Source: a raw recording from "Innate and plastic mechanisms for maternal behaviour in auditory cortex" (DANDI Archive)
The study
The authors image calcium in excitatory or inhibitory neurons of the auditory cortex of female mice while playing pure tones, recorded pup distress calls, or calls morphed in tempo. They ask how much of the cortex's sensitivity to pup calls is innate, and how experience with pups and oxytocin shape it.

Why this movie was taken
It is one of many recordings made before co-housing, at first retrieval and afterwards, to compare sound responses across stages. This virgin female (C57BL/6) was co-housed with a mother and litter, tested for pup retrieval every 12 h, and had just begun to retrieve. Pure tones in half-octave steps were played; sound times are not stored. In vivo two-photon imaging of a calcium indicator (not named) in excitatory neurons: a cell brightens as calcium rises with firing. One grey panel, 232 frames about 0.26 s apart, 0 to 59.14 s, excerpted from raw frames 1089-1322 of 1450. A 3-frame running mean (0.8 s) and slight smoothing blur brief events; contrast is fixed; motion and bleaching are not corrected. Scale not recorded; the view may be rotated or mirrored. The clip was not chosen for its content and may be uneventful.

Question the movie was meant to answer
Do excitatory neurons change in brightness while tones are being played, and if so, which cells, when, and together or separately?

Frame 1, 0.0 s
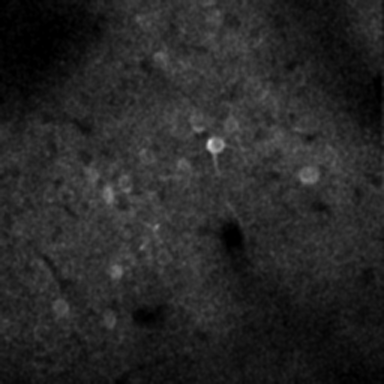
These are excitatory neurons of the auditory cortex, seen through a dim mesh of their dendrites and axons, the neuropil. Tone information reaches them from the auditory thalamus and neighbouring cortical cells. When synaptic drive makes a neuron spike, voltage-gated channels admit calcium, the indicator binds it and the soma brightens, then fades over roughly a second as calcium is pumped out. In other work, tone responses in mouse auditory cortex are sparse and variable from trial to trial, with neighbours often tuned differently. The recording therefore asks which cells tones recruit, and whether together or separately, in a female that has just begun retrieving pups.

At this moment most of the population looks quiet: a scattering of somata stands only slightly above the neuropil, several as rings because the indicator fills the cytoplasm and is largely kept out of the nucleus. One neuron is far brighter, with a process leaving its soma, probably a dendrite. It may be firing, or simply hold more indicator or a high resting calcium; one frame cannot separate these. Small bright spots among the dimmer cells are probably pieces of dendrite crossing the plane. The dark gaps are probably blood vessels or their shadows, so dimness there says nothing about firing.

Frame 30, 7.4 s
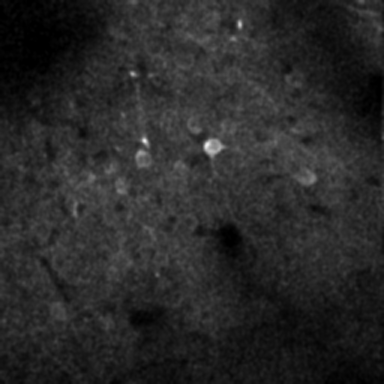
The brightest neuron's calcium fell and then rose sharply, so its glow at the start was not simply extra indicator. Its soma dimmed over about five seconds until it barely exceeded its neighbours, became brighter than before by 6.1 s and was still bright at 7.4 s. Renewed spiking is the likely cause.

It was not first. A small ring-shaped neuron brightened from about 5.2 s, half a second earlier, peaked near 5.6 s and had mostly faded by 7.4 s. A compact bright spot beside another, dimmer soma and an elongated neurite rose within a few tenths of a second of it. The neuropil also rose slightly over the whole field, by roughly 7 percent around 5.6–5.9 s. Elsewhere, cortical neuropil signals reflect many axons, dendrites and synapses together (PMC5519560), so shared network input probably accompanied this sparse somatic firing. A tone could supply that input, but so could spontaneous activity.

By 7.4 s a thin process ran from the compact spot to a second spot. This is probably a dendrite carrying a calcium rise from back-propagating spikes or local input. However, the rightmost cell changed shape and the tissue had just slid slightly, so movement may have brought some of these processes into the plane.

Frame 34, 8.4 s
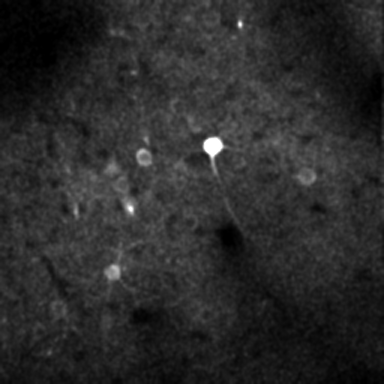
The brightest neuron fired harder, probably in a burst on top of calcium left from its earlier activity. Its soma climbed until it saturated the display by 7.9 s, so its true peak cannot be read. From 7.7 s a forked process lit up well beyond the soma, most likely a dendrite in which back-propagating spikes opened calcium channels. The thinner side process had faded again by 8.4 s, while the soma stayed saturated.

A second neuron, indistinguishable from the neuropil until 7.9 s, emerged at 8.2 s and was bright with several fine dendrites by 8.4 s. A compact spot above it, perhaps a dendrite or part of a soma, rose slightly ahead of it. These cells therefore joined half a second or more after the first. They need not be separately driven, however: the neuropil across the whole field rose with them, reaching roughly a tenth above its quiet level by 8.2 s. A common input that recruits cells at different delays would look like this, as would spread through local recurrent connections. The earlier dendritic spot and its thin process faded. The rightmost cell returned to a ring, so a small focus shift may contribute to some of these changes.

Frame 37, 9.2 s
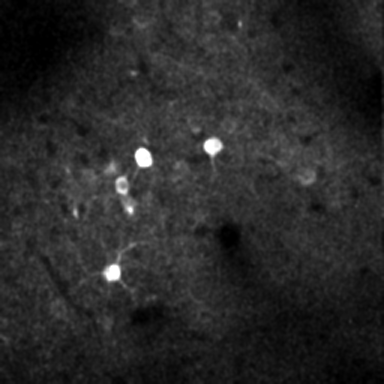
Several neurons are now recruited within about a second, on top of a broad rise in network activity. The neuron that led is recovering: its long dendrite has faded back to a short stub by 9.0 s, and its soma is dropping below saturation by 9.2 s. Thin dendrites usually clear calcium faster than a soma because they have more membrane per volume, although a slight focus shift could also hide part of the process.

Meanwhile the multi-dendrite neuron climbed to saturation by 9.0 s, its branches brightening with it, as expected if spikes back-propagate. A larger ring-shaped neuron, the dim soma beside the early dendritic spot, rose in the same quarter-second, between 8.4 and 8.7 s, and saturated by 9.0–9.2 s. The small ring-shaped neuron that had been active around 5.6 s followed half a second later. The compact spot beside it weakened as these cells rose, so it probably does not belong to the multi-dendrite neuron.

The neuropil stayed raised by roughly a tenth from about 8.0 to 9.0 s and was falling by 9.2 s. Shared synaptic input that pushes only a few cells to burst fits best. Short delays between them could come from recurrent excitation or different thresholds. Whether a tone or spontaneous activity supplied the input is unknown.

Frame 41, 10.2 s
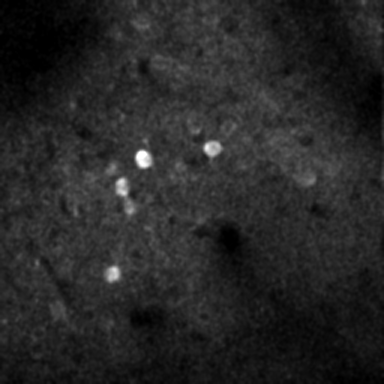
The burst of activity is ending: no new neuron joins, the neuropil across the field falls back to its quiet level by about 9.7 s, and the recruited cells clear calcium. The leading neuron dims steadily. The multi-dendrite neuron holds until about 9.5 s, then falls more steeply, its branches nearly gone by 9.7 s while its soma is still bright. The smaller ring-shaped neuron peaks around 9.5–9.7 s before dimming, and its larger neighbour stays saturated longest, only easing by 10.2 s. Shared input has probably ended and spiking has stopped or slowed in most cells, leaving pumps and exchangers to remove the calcium.

Part of this fading may be movement. The small neuron's dark nucleus fills in, the rightmost cell blurs from ring to blob, and two faint rings sharpen near the leader, so the focal plane is probably shifting. The decay rates, and the apparent loss of dendrites, are therefore uncertain. Differing declines show that the cells reached different calcium loads or stopped at different times. They do not show whether their drive was shared, nor whether a tone supplied it.

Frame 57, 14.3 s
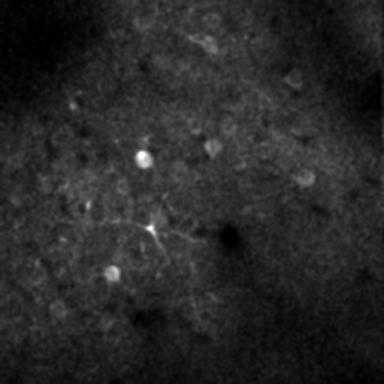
The population becomes active again after a short pause, in small groups rather than all at once. The larger ring-shaped neuron dims until 11.0 s, then climbs back to saturation by 12.3 s and holds through 13.1 s before fading, most likely a new bout of spiking. Two neurons farther up brighten together around 11.0–11.8 s, while the smaller ring-shaped cell sinks almost into the neuropil. At 13.1–13.3 s the first leader brightens with a short process, and a neuron at the far left, invisible at 12.5 s, appears at the same time with fine branches spreading from its soma. The neuropil rises with these events by only about 5–7 percent.

Between 13.6 and 14.3 s a branching structure lights up, with thin dendrites spreading from a node smaller than the neighbouring somata. It is probably a dendritic branch point or the edge of a soma, filled with calcium by spikes or local dendritic input. A faint process lay at the same site at 11.0 s, and other cells change outline by 14.3 s, so a focus shift may have helped expose it. Small pairs of cells may share input, whether from tones or spontaneous activity.

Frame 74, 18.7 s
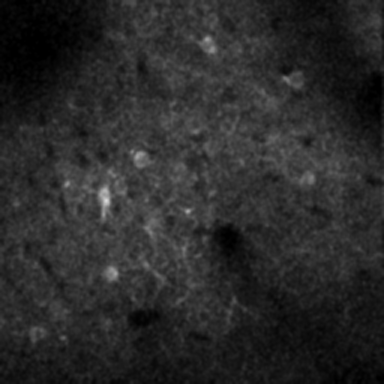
The activity winds down into a lull, and then the network begins to rise again. The branching structure peaks around 15.1 s, its dendrites most extended, as expected if back-propagating spikes carry calcium outward. Its thin branches are largely gone by 15.9 s, while the node and one thick stub fade until about 17.9 s, fitting faster clearance in fine processes. A dim soma beside the node rises and falls with it, so the node is probably the base of a dendrite from a cell lying mostly out of plane.

The bright round somata on either side do not simply fade. The lower one rises with the branching structure until 14.8 s and the upper one rebounds briefly near 15.4 s, so some firing was probably still going on. Both then decline, each losing about half its signal in one and a half to two seconds, slower than the roughly one-second fade I first gave. A heavy calcium load could explain this.

The neuropil is lowest around 17 s, then rises by about a tenth by 18.7 s. An upper neuron brightens with it at 18.0–18.4 s. By 18.7 s an elongated neuron with a descending process has brightened where only a faint streak lay at 17.9 s. New spiking driven by returning network input is likely, although other cells and fibres appear or vanish too, so a focus shift may contribute. A tone trigger cannot be confirmed.

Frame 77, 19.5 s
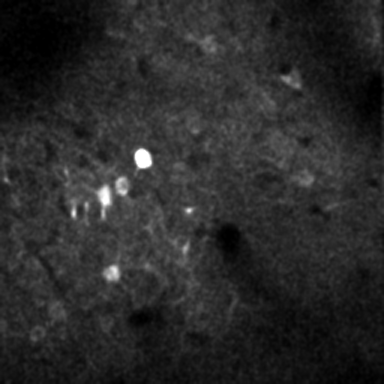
A local group of neighbouring neurons is now active within less than a second, during a broad rise in network activity. The elongated neuron keeps gaining calcium and saturates by about 19.2 s, which strengthens the case that it is spiking. The round soma above it, probably the larger ring-shaped neuron that fired at 8.7–13 s, rises fastest: a modest ring at 18.9 s, its cytoplasm saturates around a still-darker nucleus at 19.2 s, and the whole soma saturates by 19.5 s, probably from a burst. The smaller ring-shaped cell between them and the lower round soma brighten in the same step. Two of these partners also followed it closely at 8.7–9.7 s.

Two short processes beside the elongated neuron strengthen in parallel, as do two dendritic spots near the vessel-like gap. The neuropil is also raised, by roughly a tenth around 18.7–19.2 s and most strongly around the active group. Shared thalamic input or local recurrent excitation could therefore link these cells, but without sound times a tone cannot be separated from spontaneous firing.

Oblique dendrites below the group fade. The rightmost upper cell turns from a ring into a brighter wedge; a focus shift may change its outline, but its calcium is probably rising as well.

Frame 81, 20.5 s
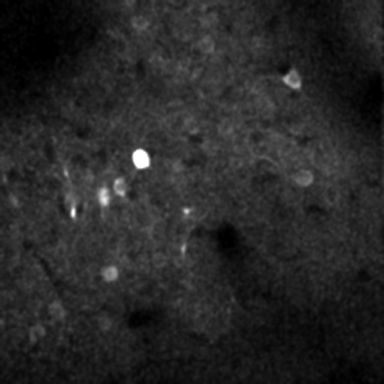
The local group rose nearly together but is now separating, so its members probably do not share one spike pattern. The round soma stays saturated throughout, either still firing or holding so much calcium that its decline is hidden above the display limit. The elongated neuron drops below saturation by about 20.0 s and keeps dimming, its descending process nearly gone by 20.5 s, consistent with spiking having slowed and calcium being cleared. The ring-shaped cell between them eases only slightly. The neuropil has fallen almost to its quiet level by 20.5 s, so the broad input that accompanied the group's onset has probably ended.

Of the two short processes beside the elongated neuron, one fades by 20.0 s while the other stays bright, so the bright one may belong to a different cell.

One neuron is still gaining calcium: the rightmost upper cell, which had begun to brighten about a second earlier, becomes clearly bright around its dark nucleus by 20.5 s. Its steady rise is probably slow or repeated spiking. The tissue slides slightly sideways meanwhile and faint rings sharpen elsewhere, so a focus shift may sharpen that cell and exaggerate some of the fading, including that of the lower round soma.

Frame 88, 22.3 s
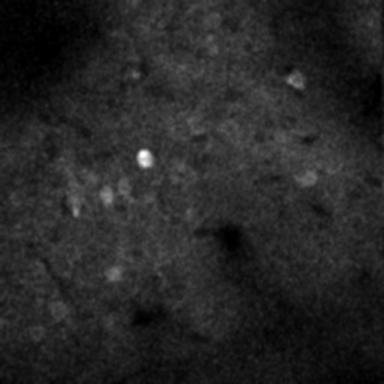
The local group is winding down, and its strongest member is now visibly clearing calcium. The round soma stays saturated through about 21.5 s, then falls below the display limit and is dimmer by 22.3 s, though still far brighter than its neighbours. More than two seconds of saturation followed by a slow decline fits a heavy calcium load, perhaps prolonged by trailing spikes, being pumped out.

The weaker cells are harder to read. The elongated neuron and the ring-shaped cell change little until 21.0 s, then dim and blur together by 21.5 s. The bright process beside them and two dendritic spots farther right weaken in the same step, and the rightmost upper cell also loses its crisp ring. Such a shared drop points to a focus shift added to any calcium decay, so it is not evidence that they stopped firing together.

A faint spot appears in the upper tissue from 21.8 s, possibly a process moving into the plane. No soma clearly joins, and the neuropil shows no broad response.

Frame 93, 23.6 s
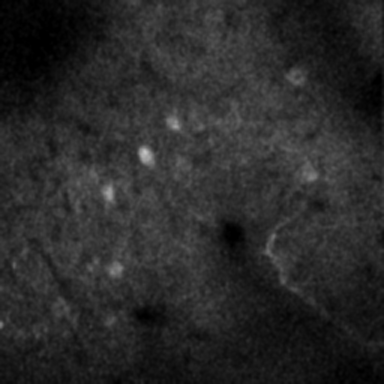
The imaged tissue jumps to a slightly different plane as a long neurite lights up near the dark vessel-like gap. Between about 22 and 24 s the field slides by roughly a third of a soma width and its fine pattern stops matching the earlier one, so brightness changes in this interval cannot be read simply as firing. No soma visible in the plane brightens along with the neurite. It is faint at 23.0 s, stronger from about 23.3 s, and by 23.6 s can be traced past its bend over many soma widths, with fine side branches seen briefly. Near-synchronous brightening along such a length would fit spikes carrying calcium through a dendrite, or possibly an axon, of a neuron lying out of plane. The plane moving onto an already bright process is about equally likely.

A small soma near the fading round neuron also emerges between 23.0 and 23.3 s, with the same two explanations. The round neuron keeps clearing calcium, gradually at first; its sharper drop and narrower outline at 23.6 s probably include the focus change. The neuropil rises by about a tenth, most strongly in the tissue beside the gap where the neurite lies. That could be network activity or simply brighter tissue entering the plane, and a tone trigger remains unproven.

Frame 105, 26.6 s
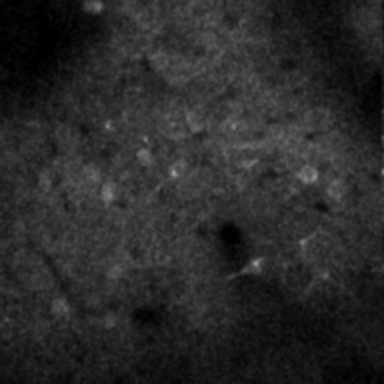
The earlier active group keeps losing calcium, while the displaced plane shows a different set of neurites. The round neuron is still bright at 24.1 s, then dims to a pale soma over the next two seconds, as expected if spiking has ended and pumps are clearing a heavy load. The elongated neuron to its lower left nearly vanishes by 25.1 s and returns by 26.1 s, more likely its soma leaving and re-entering focus than a new bout of spiking. The first leader above the vessel-like gap is barely visible, probably because it lies outside this plane.

The long neurite breaks into fragments by 24.1–24.8 s and is gone by 25.6 s, and the small soma beside the round neuron is already gone by 24.1 s. Beside the gap, a different node with a tapering process is faintly present by 24.8 s and grows to clear brightness by 26.6 s, probably a small soma or dendritic branch point filling with calcium.

Several cells change outline and the uppermost right ring disappears, so the plane is still unsteady. The neuropil remains raised throughout, by roughly 7 to 13 percent. Its persistence for seconds in the shifted plane suggests that brighter tissue is part of the cause, though network activity may add to it.

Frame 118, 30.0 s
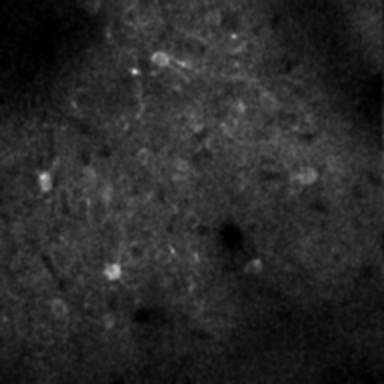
While the plane remains displaced, activity appears in two bouts among neurons not seen together before. First, around 27.1–27.4 s, a small neuron right of centre, an oblique process by the rightmost cell and nearby neurites brighten together, and are mostly faded by 28.9 s. The neuropil peaks with them, nearly a fifth above its quiet level and most strongly in that same tissue, then falls by 28 s. A local burst of network input would explain this, but the tissue pattern departs most from normal at that moment, so movement is probably a large part of it.

The neuron at the far left rises gradually from about 26.4 s and is strongly active from 28.9 s. It occupies the site that lit up briefly at 13.3 s, so it is probably a repeat-firing cell.

Between 29.4 and 30.0 s a round soma at lower left, probably the multi-dendrite neuron of 9 s, brightens steeply. It was already faintly visible, so renewed spiking is likelier than movement. Over the same interval an upper ring-shaped neuron strengthens and a long dendrite lights up beside it, as expected if its spikes back-propagate. A shared tone could recruit these distant cells, but so could spontaneous network activity.

The node beside the vessel-like gap loses its process and takes on a rounded outline, favouring a small soma over a branch point.

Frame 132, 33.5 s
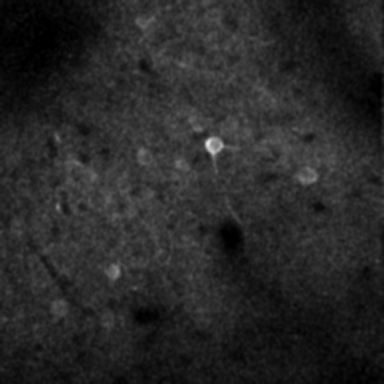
Activity narrows from the widely spaced set to a single neuron that is most likely spiking, as the tissue settles back into its earlier plane. Above the vessel-like gap, this cell is barely visible at 31.7 s and a pale ring at 32.3 s, then brightens strongly by 33.0 s and further by 33.5 s. It lies where the first leader lay. Its pale return around 32 s may be the plane coming back, but the strong rise afterwards happens while the tissue is steady and fits repeated spikes adding calcium. Two processes light up with its soma, and a thin segment farther along the descending one is probably the same dendrite re-entering the plane. No other soma rises with it and the neuropil changes by only a few percent, so its drive looks separate.

The earlier set disperses at different rates. The far-left neuron is nearly gone by 31.2 s, while the lower-left round soma stays bright until about 31.7 s and then clears slowly. A ring-shaped cell left of centre rises modestly around 31.2 s and fades.

The upper neuron's soma dims by 30.5 s while the process beside it brightens, which weakens my view that they were one cell; a focus shift could also explain the mismatch.

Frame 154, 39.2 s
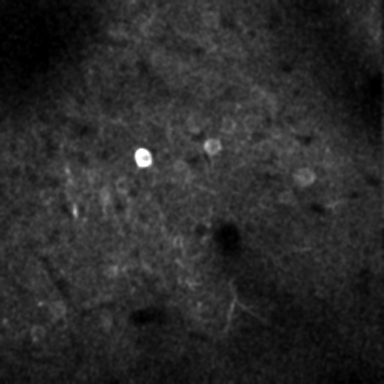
After a few quiet seconds, activity passes from one neuron to another. The cell above the vessel-like gap dims by 34.6 s, then brightens again with its descending process by 35.3 s, peaks higher than before near 35.6 s and is still bright at 36.4 s. The tissue barely moves through this dip and rebound, so a second bout of spiking is likely. The cell then clears calcium to a pale ring by 39.2 s, while the lower-left round soma also fades.

Its neighbour, the round neuron that burst at 19.5 s, had been only a faint ring. It becomes a clear ring at 38.1 s and saturates by 39.2 s, its cytoplasm surrounding a smaller, darker nucleus. Such a steep rise in a cell already in the plane most likely reflects a burst. No other soma rises comparably, but it is not alone: the elongated neurite at far left and, faintly, the elongated soma beside it rise at the same time, as they did with it around 19.5 s. The neuropil also rises by about 8 percent across the field. Shared input to a small group is therefore likelier than drive to this cell alone; a tone trigger remains unproven.

By 39.2 s a forked neurite appears below the gap. It may be an active dendrite, but doubled outlines at 38.1 and 39.2 s indicate tissue movement that could have exposed it.

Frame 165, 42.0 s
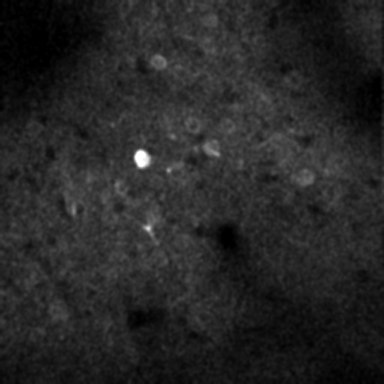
The neuron that burst at 39.2 s slowly unloads calcium, while a separate dendritic structure becomes active below it. By 39.7 s even its darker nucleus is lost in saturation. Its bright area then shrinks steadily, to about half by 41.5 s, so its calcium probably peaked near 39.5 s and spiking slowed soon afterwards. The neuropil, raised at the burst, is back at its quiet level by about 40 s.

Below it, a branching node with a tapering process emerges at 40.5 s, is brightest around 41.0–41.7 s and weakens by 42.0 s, its process shortening. It lies at the same site as the branching structure of 14–15 s, so the same cell is probably active again. A faint soma-like haze beside the node rises with it, as it did then, which fits a dendrite carrying a calcium rise from a cell mostly out of plane. Its onset, over a second after the burst, argues against one shared trigger.

The forked neurite below the gap fades by 41.0 s and the far-left spot dims after 39.7 s. A faint upper ring appears by 41.5 s, while other rings vanish, so a focus shift probably contributes.

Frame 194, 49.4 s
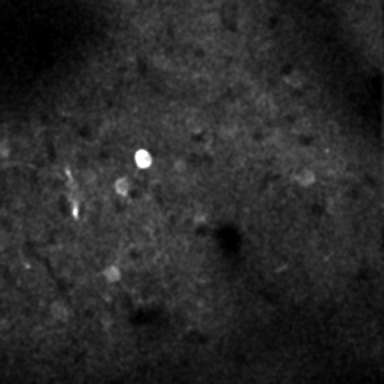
The neuron that burst at 39.2 s clears its load and then fires again, this time with other nearby cells and neurites. Its soma drops below saturation between 43.3 and 44.5 s and is pale by 46.9 s, as expected if spiking stopped and pumps took over. It recovers slightly by 48.1 s and saturates by 49.2 s, most likely a new burst.

Its partners are familiar. The elongated far-left neurite rises in near step, from about 48.3 s, and by 49.4 s the ring-shaped neighbour and the lower-left round soma are brightening too, the same set that rose with it around 19.5 s. The neuropil is raised by about 5 percent from 47.6 s. Recurrence of the same cells favours shared or mutual input over chance, although a focus shift could help expose the weaker ones and no tone can be assigned.

The branching node below dims until about 42.5 s, then has a second and larger rise: by 43.3 s it is brighter, with long dendrites extending to both sides and the adjacent soma-like haze brightening too. That supports a dendritic base filled by spikes of a mostly out-of-plane neuron. The thin branches are gone by 44.5 s, before the node and haze fade, fitting faster clearance, although movement may contribute.

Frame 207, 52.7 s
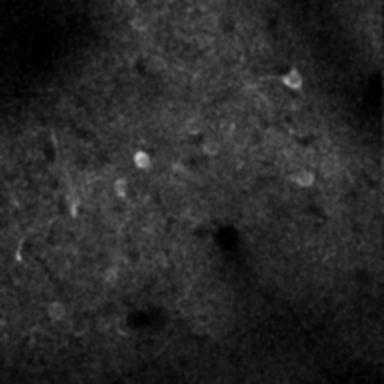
The group active at 49.4 s comes apart into separate time courses, and then a distant neuron joins. The neuron that burst has its largest bright area at 49.2–49.4 s and then shrinks, leaving saturation around 51–52 s as it clears. The lower-left round soma peaks next: at 49.9 s fine dendrites radiate from it, which makes spiking likelier than a mere focus shift. Those branches are gone by 50.4 s and the soma then sinks toward the neuropil. The ring-shaped neighbour peaks last, around 50.4–51.2 s, with a short process lit. Two dendritic spots near the vessel-like gap rise with it, the same pair that lit at 19–20 s, while the far-left neurite stays bright throughout. The same set is therefore recruited again, but over about two seconds rather than at one instant. That fits prolonged shared drive or activity spreading among connected cells better than a single brief trigger.

By 52.7 s an upper-right neuron, a faint ring at 49.4 s, brightens within half a second around a darker nucleus, with a long dendrite lit toward the tissue centre. A burst with back-propagating spikes is likely. The far-left neurites dim over the same half-second and a curved neurite strengthens nearby, so a focus shift probably contributes. The neuropil, slightly raised at first, settles by about 51 s and is only beginning to rise again at the end.

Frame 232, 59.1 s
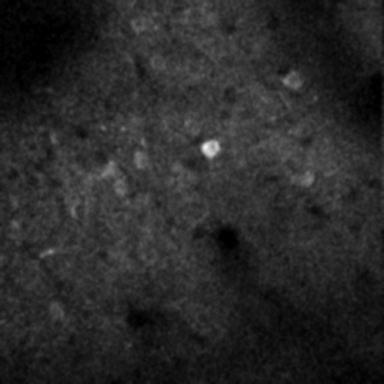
Activity keeps returning to a few neurons, some of which fire again within seconds. The upper-right neuron goes on rising to a peak near 53.5 s. The cell above the vessel-like gap, probably the one active around 33–36 s, follows within a second: a faint ring becomes saturated cytoplasm around a dark nucleus by 53.8 s, its descending dendrite lit. The neuropil rises by about 6 percent overall, most around the upper-right cell. The upper-right neuron fades almost to the neuropil by 57.1 s, while the cell above the gap clears more slowly, its process lost before its soma dims. By 59.1 s that cell is bright again, most likely from new spiking, and the upper-right neuron recovers weakly as the neuropil rises again.

In between, the ring-shaped neighbour reappears strongly by 57.1 s with a thin dendrite, then fades. The round neuron above it about doubles and the far-left neurite returns within a few tenths of a second. They are members of the set that rose together at 49–51 s, so joint recruitment is likely, though a small tissue shift just before could add to the weaker changes.

Across the clip, excitatory neurons are active sparsely, sometimes singly and sometimes as a recurring local group, and several of these events ride on brief neuropil rises of roughly 5 to 10 percent. Whether tones drove them remains unresolved without sound times.

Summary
Excitatory neurons of the auditory cortex receive thalamic and local input. When they spike, calcium enters and the indicator brightens, then pumps clear it. Here firing stayed sparse, but the neuropil was not constant: brief rises of roughly 5–10 percent crossed the field, notably at 5.6–5.9, 8–9, 18–19.5, 39, 48–49, 53 and 59 s. One central neuron, bright at 0 s, fired at 6–9 s, weakly at 13 s, at 33–36, 54 and 59 s. A nearby group behaved differently: its left neighbour, a smaller ring-shaped cell, a far-left neurite and often a lower-left multi-dendrite cell rose within about two seconds of one another near 9, 19.5 and 49–51 s, and in part at 39 and 57 s. A branching dendrite with a hazy soma lit up at 14–15 and again at 41–44 s. From about 23 to 31 s the tissue sat in a slightly different plane, so many cells and neurites seen only then may have moved into view rather than begun to fire.

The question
Partly. Excitatory neurons clearly changed brightness, and the strongest changes are steep rises in somata already in the plane. The central neuron is bright at 0.0, 7.9, 35.6, 54 and 59.1 s; its left neighbour at 9.2, 12.3, 19.5, 39.4 and 49.2 s; the upper-right neuron more weakly at 20.5 s and strongly at 53.5 s. Some fire separately, as the central neuron does at 33–36 s. Others are recruited together, repeatedly and in the same company, then decay on different time courses. The movie cannot show whether tones drove any of this: sound times are missing, the neuropil rises follow no regular interval, and spontaneous firing would look similar. In other mice, small spontaneous or sound-triggered body twitches also go with auditory cortical activity (PMC13326863). Saturation, averaging and focus shifts limit timing and weak events.

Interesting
1. The same local group recurs. The left neighbour, small ring-shaped cell, far-left neurite and lower-left cell rise together more often than shifted versions of their own traces would, while the central neuron keeps its own schedule. They could share tuning or be connected. Confidence in the recurrence is moderate, from about five events; in its cause, low. Motion-corrected traces aligned to known tone times, against silence, would test it.

2. Several somatic bursts ride on neuropil rises. Neuropil elsewhere reports the pooled activity of many axons and dendrites (PMC5519560), so broad input may reach the field while only a few cells burst. Confidence is moderate outside 23–31 s: the rises appear in separate patches of tissue and tissue movement did not predict them, but focus could still add to them. A calcium-independent marker would separate the two.

3. Thin dendrites lose signal before their node or soma (9.0, 15.9 and 44.5 s). This fits faster clearance where membrane is large relative to volume; slower somatic kinetics are also reported in visual cortex (PMC6974354). Confidence is moderate, since focus shifts could hide branches. Fast volumetric imaging would test it.

